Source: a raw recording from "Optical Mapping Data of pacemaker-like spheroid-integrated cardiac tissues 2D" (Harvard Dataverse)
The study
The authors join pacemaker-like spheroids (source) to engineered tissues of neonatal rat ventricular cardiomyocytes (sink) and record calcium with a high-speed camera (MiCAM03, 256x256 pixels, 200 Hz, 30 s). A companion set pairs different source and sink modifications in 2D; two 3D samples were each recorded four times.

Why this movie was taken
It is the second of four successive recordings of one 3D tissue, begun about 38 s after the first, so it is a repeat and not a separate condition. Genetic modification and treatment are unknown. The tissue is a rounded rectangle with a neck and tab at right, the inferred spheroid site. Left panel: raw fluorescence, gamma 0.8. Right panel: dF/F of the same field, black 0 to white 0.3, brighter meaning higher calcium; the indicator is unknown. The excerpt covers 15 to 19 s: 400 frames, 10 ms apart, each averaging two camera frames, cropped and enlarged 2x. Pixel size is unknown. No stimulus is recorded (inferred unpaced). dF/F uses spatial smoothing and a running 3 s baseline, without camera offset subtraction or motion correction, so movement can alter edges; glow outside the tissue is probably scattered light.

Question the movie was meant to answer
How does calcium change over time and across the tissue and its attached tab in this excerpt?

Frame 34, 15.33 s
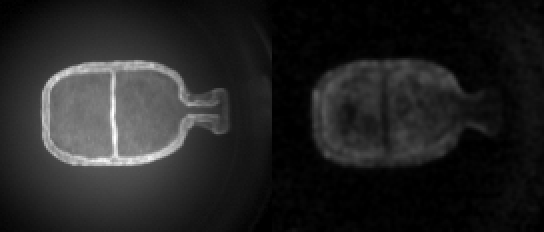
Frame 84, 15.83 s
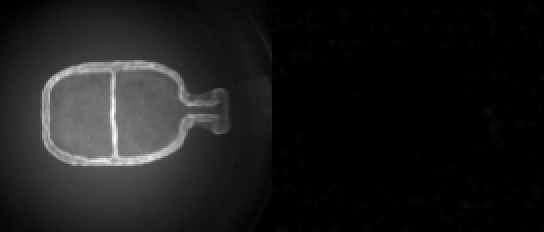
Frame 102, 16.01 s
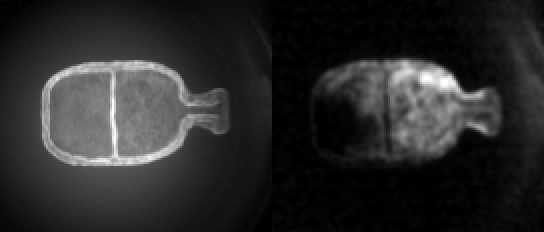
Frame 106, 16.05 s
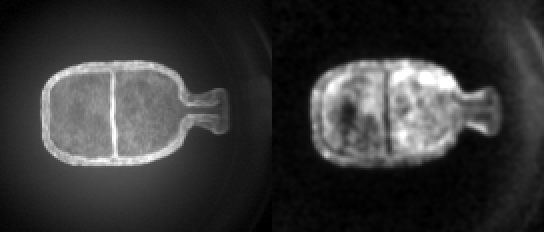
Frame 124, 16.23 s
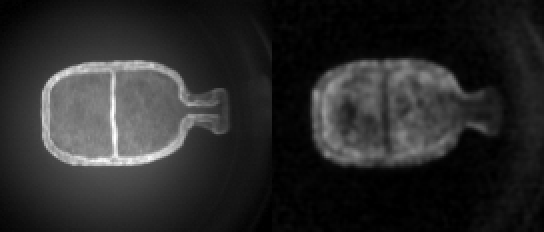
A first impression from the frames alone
The part of the tab with early calcium may fire steeply only after the sheet, as if excitation returned through the second neck arm. Before the second beat, faint calcium appears in the outer tab, including the end opposite the leading arm, from about 15.80 s. The notes place the steep rise first in the leading arm and its tab end (about 15.92 s), then the sheet's shoulder (about 15.96 s), and only then the opposite tab end and other arm. At 16.82 s in the next beat, the leading arm is strongly active while the other arm is dark. The tab, two arms and sheet form a loop, so the opposite side could be excited backward by the sheet it has just driven. Alternatively, a slow wave crosses the tab, or two cell layers overlap there, with weak source cells firing early and ordinary myocytes late. Backward invasion would matter because it could reset the source or permit local reentry. The direction of spread in the second arm has not been established.

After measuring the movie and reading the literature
Far pacemaker arm fires from its tab end
On all 15 heartbeats measured in one tissue, the far arm of the pacemaker tab rose at its tab end a few milliseconds before its middle, so its late firing does not look like excitation coming back into the tab from the heart sheet.

What cannot be tested comes first: electrical direction needs voltage mapping, and the arm's role needs a cut. All that follows is the order of calcium rise in 15 beats of one tissue, in four recordings.

The first reader saw faint early calcium in the tab's far end followed by a steep rise only after the sheet, and asked whether the sheet re-excites it backward through the second arm. The observation mostly holds. Faint calcium precedes the sheet in the upper and middle tab in 15 of 15 beats and in the far end in 11 of 15. The steep rise begins in the upper arm, reaches the shoulder and neck mouth about 30 ms later, and reaches the far arm's tab end about 10 ms after that, after the shoulder and neck mouth in 15 of 15 beats.

The proposed direction does not hold. Backward excitation predicts that the far arm's tab end rises last. Instead it leads the arm's middle in 15 of 15 beats, by 4.7 ms at half-rise, and leads the lower sheet beside the arm in 15 of 15. The order within the arm survives raw light, background subtraction, removal of leading-corner signal and restriction to the arm's outer rows. A simulated sheet-to-tab front kept the wrong order after blurring, and a simultaneous rise stayed nearly flat. So the smoothing and scatter tested do not readily produce it. Two-frame averaging cannot give a consistent spatial order by itself, but the delays are below one 10 ms frame and rest on interpolation. The four-second excerpts limit the number of beats.

Several measurements go against a tidy picture. At 80% of peak the order is lost (tab side first in 4 of 15). Against the whole sheet-end region, the tab end leads in only 12 of 15 by half-rise. Delay across the arm is as large as along it, so spread is oblique. Light from the neck's centre and the outer tab can be fitted as mixtures of neighbours.

Timings also fall from mid-arm toward the sheet, which suggests a second front entering there and a collision. I do not claim this: a simulated tab-side front alone, blurred with neck-mouth light, also peaked mid-arm. The two-ended simulation fits somewhat better, so collision remains possible, at about 40%.

The nearest opened paper mapped calcium from pacemaker spheroids into rat myocytes in patterned cultures; collisions by two paths are known in engineered strands. What is left is the rise order in one construct's second arm: ordinary spread, with no evidence of source reset or reentry.

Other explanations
A. The sheet excites the opposite tab end backward through the lower arm (the first reader's idea): about 5%. For: the lower-arm tab end follows shoulder and neck mouth in 15/15 beats. Against: it leads the arm's middle in 15/15 and the lower sheet in 15/15, and the simulated sheet-to-tab front fails.
B. Two fronts meeting inside the arm, near x=98: about 40%, a refinement of the best explanation. For: timings fall on both sides of x=98; the two-ended simulation at 1 px blur (13.0, 11.0, 8.8 ms at x=98, 96, 94) is nearest to the data (13.9, 11.0, 8.2). Against: the tab-only simulation also peaks there because neck-mouth light blurs in.
C. One oblique wave across continuous neck tissue, no separate arms: about 40%, also a refinement. For: delay across the arm equals delay along it, and half-rise grows across the neck at x=102 from -25 to +13 ms. Unresolved: centre-strip light is fitted to R2 0.998 by upper arm, neck mouth and shoulder, so may be scatter; single-row times across the neck are irregular.
D. Optical mixing creates the tab-to-middle order: about 10%. Outer-tab traces fit as mixtures of neighbours (R2 0.984 to 0.994), so the apparent wave there could be mixing; background subtraction, foot-nulling and simulation leave the arm's order.
E. Overlapping layers, early source cells and late myocytes: may explain the early foot, about 35%, compatible with the above; untestable without cell labels.

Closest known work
Nearest: PMC6864514 (passages opened), TBX18 pacemaker spheroids patterned beside neonatal rat ventricular myocytes, calcium mapped with Rhod-2. Same: source-to-sink calcium spread in patterned tissue, and slower spread within TBX18 than control spheroids (6.5 vs 10.9 cm/s). Differs: the passages read do not describe a two-armed tab. Left as new: only the order of rise in the second arm of this one construct.
PMC6062105 (passages opened): wavefronts arriving by two routes collide in engineered excitable strands; same geometry principle, but Ex293 cells, no pacemaker.
PMC6981137 (passages opened): human sinoatrial node with conduction pathways and macro-reentry under sodium channel block; shows why return would matter, but return is not shown here.
PMC5584965 and PMC10760897: search hits only, models of sinoatrial exit pathways.

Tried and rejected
A firm claim of two colliding fronts: withdrawn, because a simulated single tab-to-sheet front plus blur also peaks mid-arm. Beat-to-beat covariance to identify the driving route: uninformative (r=0.39, p=0.15). 80% timing: no order. Steepest-slope averaging in the lower sheet: noisy. Duplicate frames: none; tab unsaturated (maximum 0.245 of 0.3).

